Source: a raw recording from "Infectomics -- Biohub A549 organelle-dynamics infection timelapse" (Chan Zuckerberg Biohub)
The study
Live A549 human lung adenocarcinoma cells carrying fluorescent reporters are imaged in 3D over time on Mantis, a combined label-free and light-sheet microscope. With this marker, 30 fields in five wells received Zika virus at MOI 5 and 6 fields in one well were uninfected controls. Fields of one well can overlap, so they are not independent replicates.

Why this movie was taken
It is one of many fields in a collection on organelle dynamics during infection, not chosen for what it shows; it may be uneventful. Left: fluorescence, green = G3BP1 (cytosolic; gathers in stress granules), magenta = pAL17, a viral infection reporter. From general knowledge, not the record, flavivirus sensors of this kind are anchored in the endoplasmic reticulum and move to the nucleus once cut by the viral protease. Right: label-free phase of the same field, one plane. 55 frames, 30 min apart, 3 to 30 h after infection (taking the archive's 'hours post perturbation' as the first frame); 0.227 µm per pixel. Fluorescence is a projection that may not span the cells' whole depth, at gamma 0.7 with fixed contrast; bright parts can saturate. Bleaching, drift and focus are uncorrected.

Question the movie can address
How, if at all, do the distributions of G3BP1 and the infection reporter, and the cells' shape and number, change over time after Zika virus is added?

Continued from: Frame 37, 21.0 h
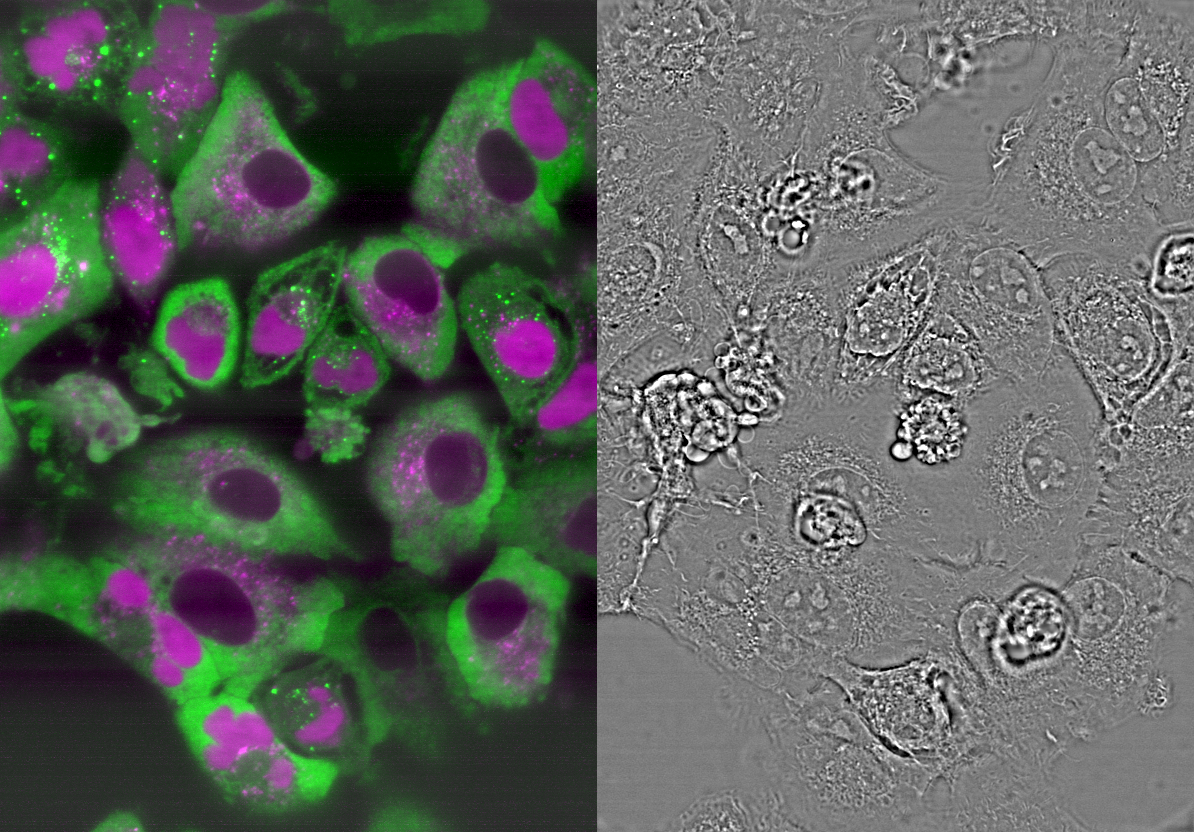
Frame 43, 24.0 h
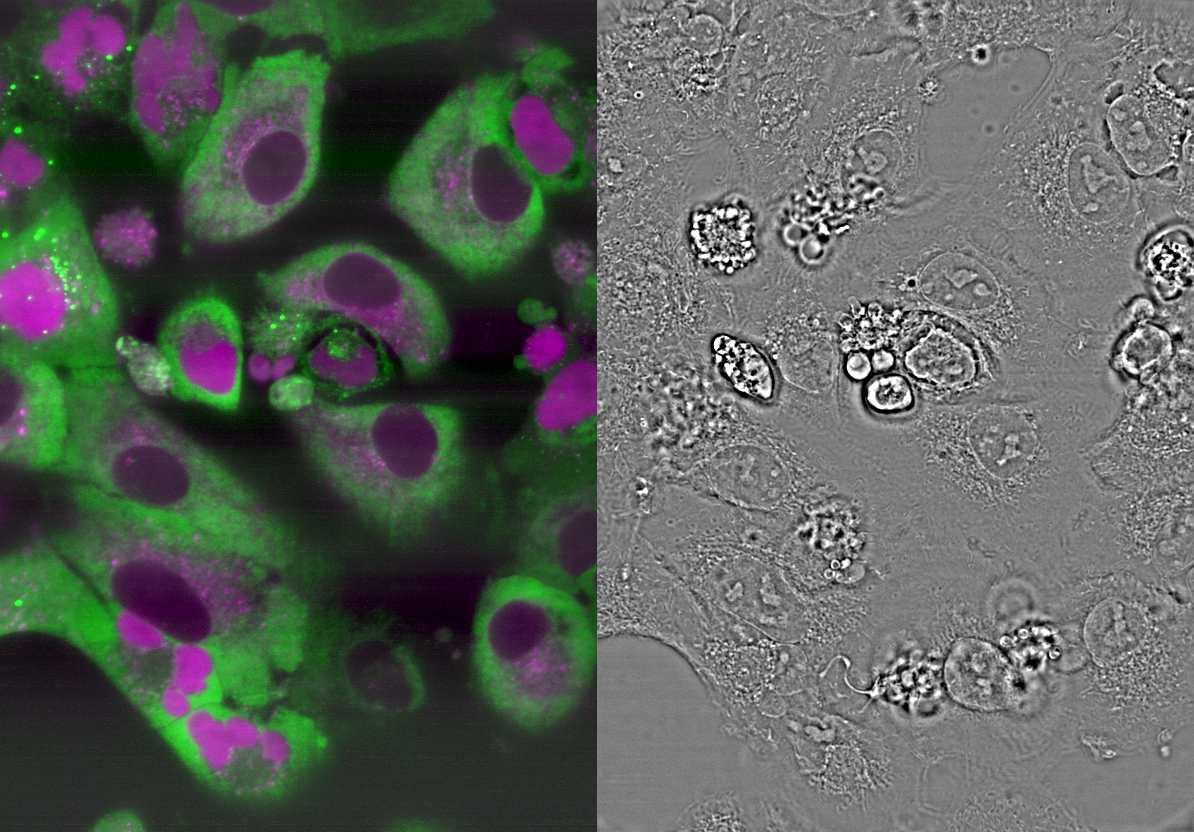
Death continues to pick off the cells with bright pAL17 nuclei. The vacuolated, G3BP1-punctate lobed-nucleus daughter below collapses into a blebbed cluster by 22.5 h, the elongated central cell by 23.0 h, the spindle-shaped cell at upper left by 23.5 h and the right-hand cell by 24.0 h. Each is still attached one frame earlier, so a slow cytopathic phase ends in a fast collapse: about 4 h after vacuoles appeared in the central cell, about 8 h in the right-hand one. The central cell's remnant holds rounded pAL17-positive bodies, consistent with nuclear fragmentation and apoptosis, though not proof.

The central cell's smaller neighbour now develops peripheral vacuoles around a juxtanuclear G3BP1 cluster and is probably following the same course. Two exceptions, the compact bright-nucleus cell beside it and the lower lobed-nucleus daughter, keep largely diffuse G3BP1 and survive, so sensor cleavage does not fix the time of death. Dark-nucleus cells stay spread and motile, one bending around the dying pair, with no visible stress granules.

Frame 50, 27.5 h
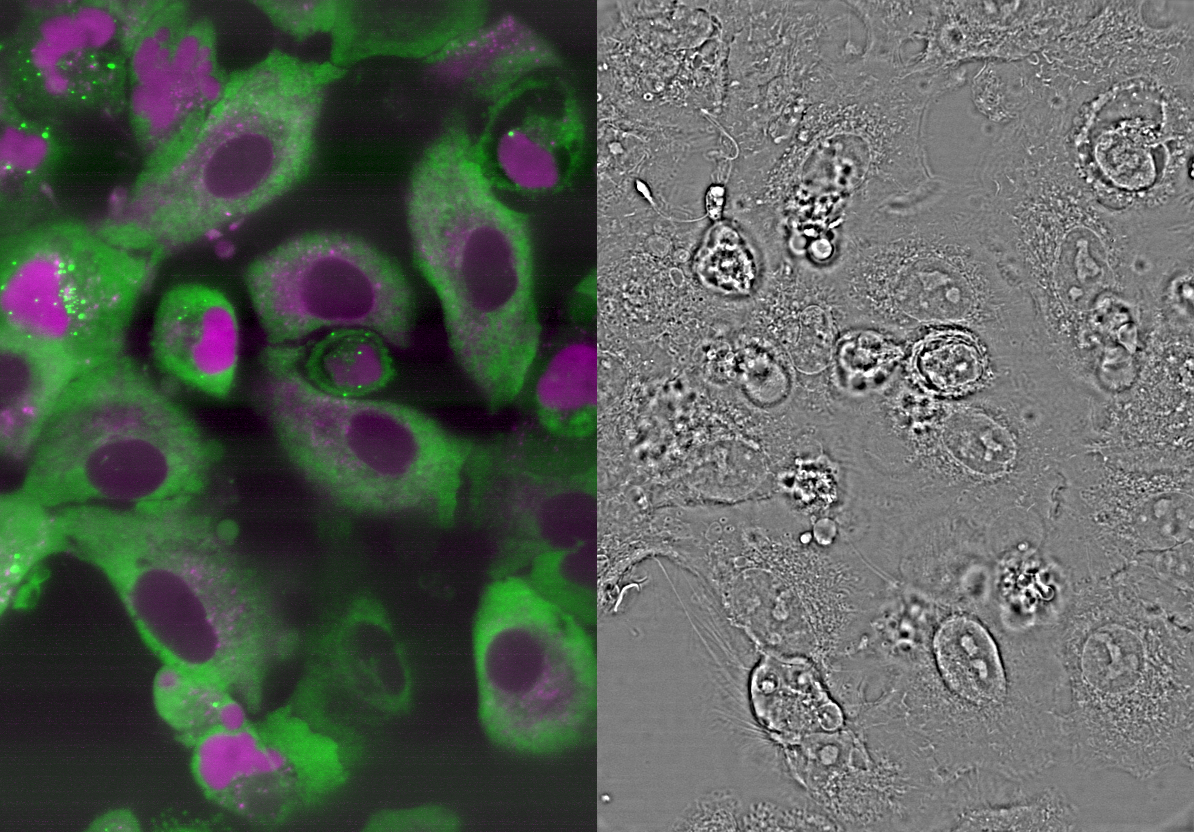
Vacuolation and G3BP1 condensation reach cells that had lagged, and the lower lobed-nucleus cell now begins to fail. The small central cell rounds by 26.0 h, its G3BP1 confined to rings and strands around vacuoles, with more discrete puncta from 27.0 h; it is still intact. The bright-nucleus cell at upper right takes a similar course, its rim of vacuoles enlarging. The compact bright-nucleus cell, an exception at 24.0 h, gains a few G3BP1 puncta from 26.0 h while its nucleus indents, so its response was probably delayed rather than absent.

Between 27.0 and 27.5 h, the lower lobed-nucleus region contracts abruptly, leaving fine retraction fibres and a rounded, vesicle-filled body holding small pAL17 fragments. Most likely a cell there is dying, though which lobes belong to it is unclear. The central remnants lose G3BP1 and pAL17 while debris persists, suggesting leakage or degradation.

The left punctate cell stays spread, so condensates can last hours without collapse. Dark-nucleus cells keep diffuse G3BP1 and still move.

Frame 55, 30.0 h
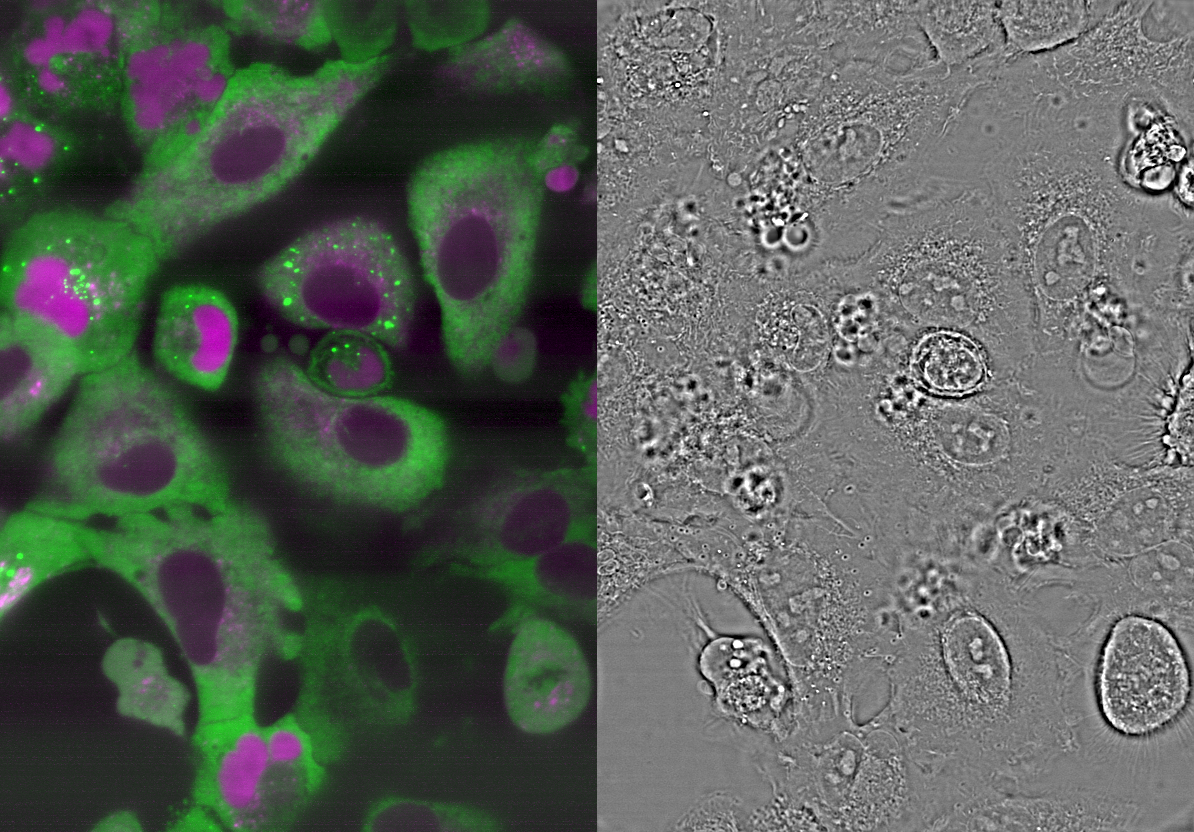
Infected-looking cells keep collapsing while a dark-nucleus cell probably still enters mitosis. The vacuolated bright-nucleus cell at upper right is attached at 28.0 h and a blebbed cluster by 28.5 h; the right-edge bright-nucleus cell contracts onto retraction fibres by 30.0 h and is probably dying. The lower ambiguity resolves: the cell with small pAL17 fragments detaches and shrinks by 28.0 h, while its neighbour with the bright, lobed nucleus stays spread. The lower-right dark-nucleus cell, with uncut pAL17 still beside its nucleus at 29.5 h, is round by 30.0 h with G3BP1 across its former nuclear area, probably entering mitosis. A top-edge cell rounds by 29.5 h and yields two daughters by 30.0 h, but it carries almost no pAL17, so its dark appearance says nothing about infection.

The upper central cell is the surprise. Its G3BP1 is diffuse at 29.5 h, yet many puncta fill its cytoplasm at 30.0 h while nuclear pAL17 stays low. This is the first clear exception to the puncta–sensor link: RNA sensing may precede detectable cleavage, or another stress may act. The movie ends too soon to tell.

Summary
This A549 colony splits into two populations after Zika challenge. Until about 7 h, G3BP1 is diffuse, pAL17 sits mainly in perinuclear spots, and cells move and divide. Nuclear pAL17 then rises in a subset, clearly by 8–9.5 h in the earliest cells and 10–12 h in others, as expected if viral protease made on endoplasmic reticulum membranes cuts the sensor. From 12.5 h, G3BP1 puncta appear mostly in these cells, probably stress granules formed as translation stalls. Some of the same cells fill with vacuoles from 14 h. Abrupt, apoptosis-like collapse takes the earliest sensor-positive cell by 12.0 h, then more cells from 17 to 28.5 h, at least 15 in all. The course varies: puncta fade in one cell, persist for hours in another, and are never prominent in the binucleate cell that dies by 19.5 h. Dark-nucleus cells remain spread, with diffuse G3BP1 until one exception at 30 h. They may be uninfected, or infected but lagging.

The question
Largely answered for this field. Both distributions change: pAL17 is mainly perinuclear at 3.0 h and nuclear in many cells by 15.0 h, while G3BP1 goes from diffuse to punctate in a subset (12.5, 15.0, 24.0 and 30.0 h). Some cells vacuolate (15.0 and 24.0 h), then collapse; remnants accumulate through 24.0 and 30.0 h. In two fields of the uninfected well, sampled over the same hours, nuclei stay dark, G3BP1 puncta do not build up, and cells fill the space with only isolated deaths; a field from another infected well shows nuclear pAL17, puncta, vacuoles and deaths. This ties the changes to the virus-treated wells, though without an independent infection stain no single cell's infection is proven, and there is only one control well. Divisions and movement add cells, so net number is not measured.

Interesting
1. The upper central cell fills with G3BP1 puncta between 29.5 and 30.0 h while nuclear pAL17 stays low. RNA sensing may precede detectable sensor cleavage, or a signal or stress from dying neighbours may act. The puncta are clear, the cause is unknown. Test: longer imaging, double-stranded RNA staining and PKR knockout.

2. Death is poorly timed by sensor signal or condensates: the thin cell vacuolates for over six hours, the first cell to gain nuclear pAL17 dies by 12.0 h without clear puncta, and the compact and lower lobed-nucleus cells survive to 30 h with bright nuclei. Viral load or death thresholds may differ. The variation is clear, the explanation is a guess. Test: single-cell tracking with viral RNA and caspase reporters, with and without caspase inhibition.

3. Two lower divisions, at about 5.5 and 10.5 h, yield lobed or fragmented nuclei. Uninfected cells of this line often have lobed nuclei too, so A549 instability or an effect of the reporters or imaging is more likely than the virus; a modest viral contribution is not excluded. Test: compare division outcomes in infected, uninfected and low-light fields, with chromosome and spindle markers.

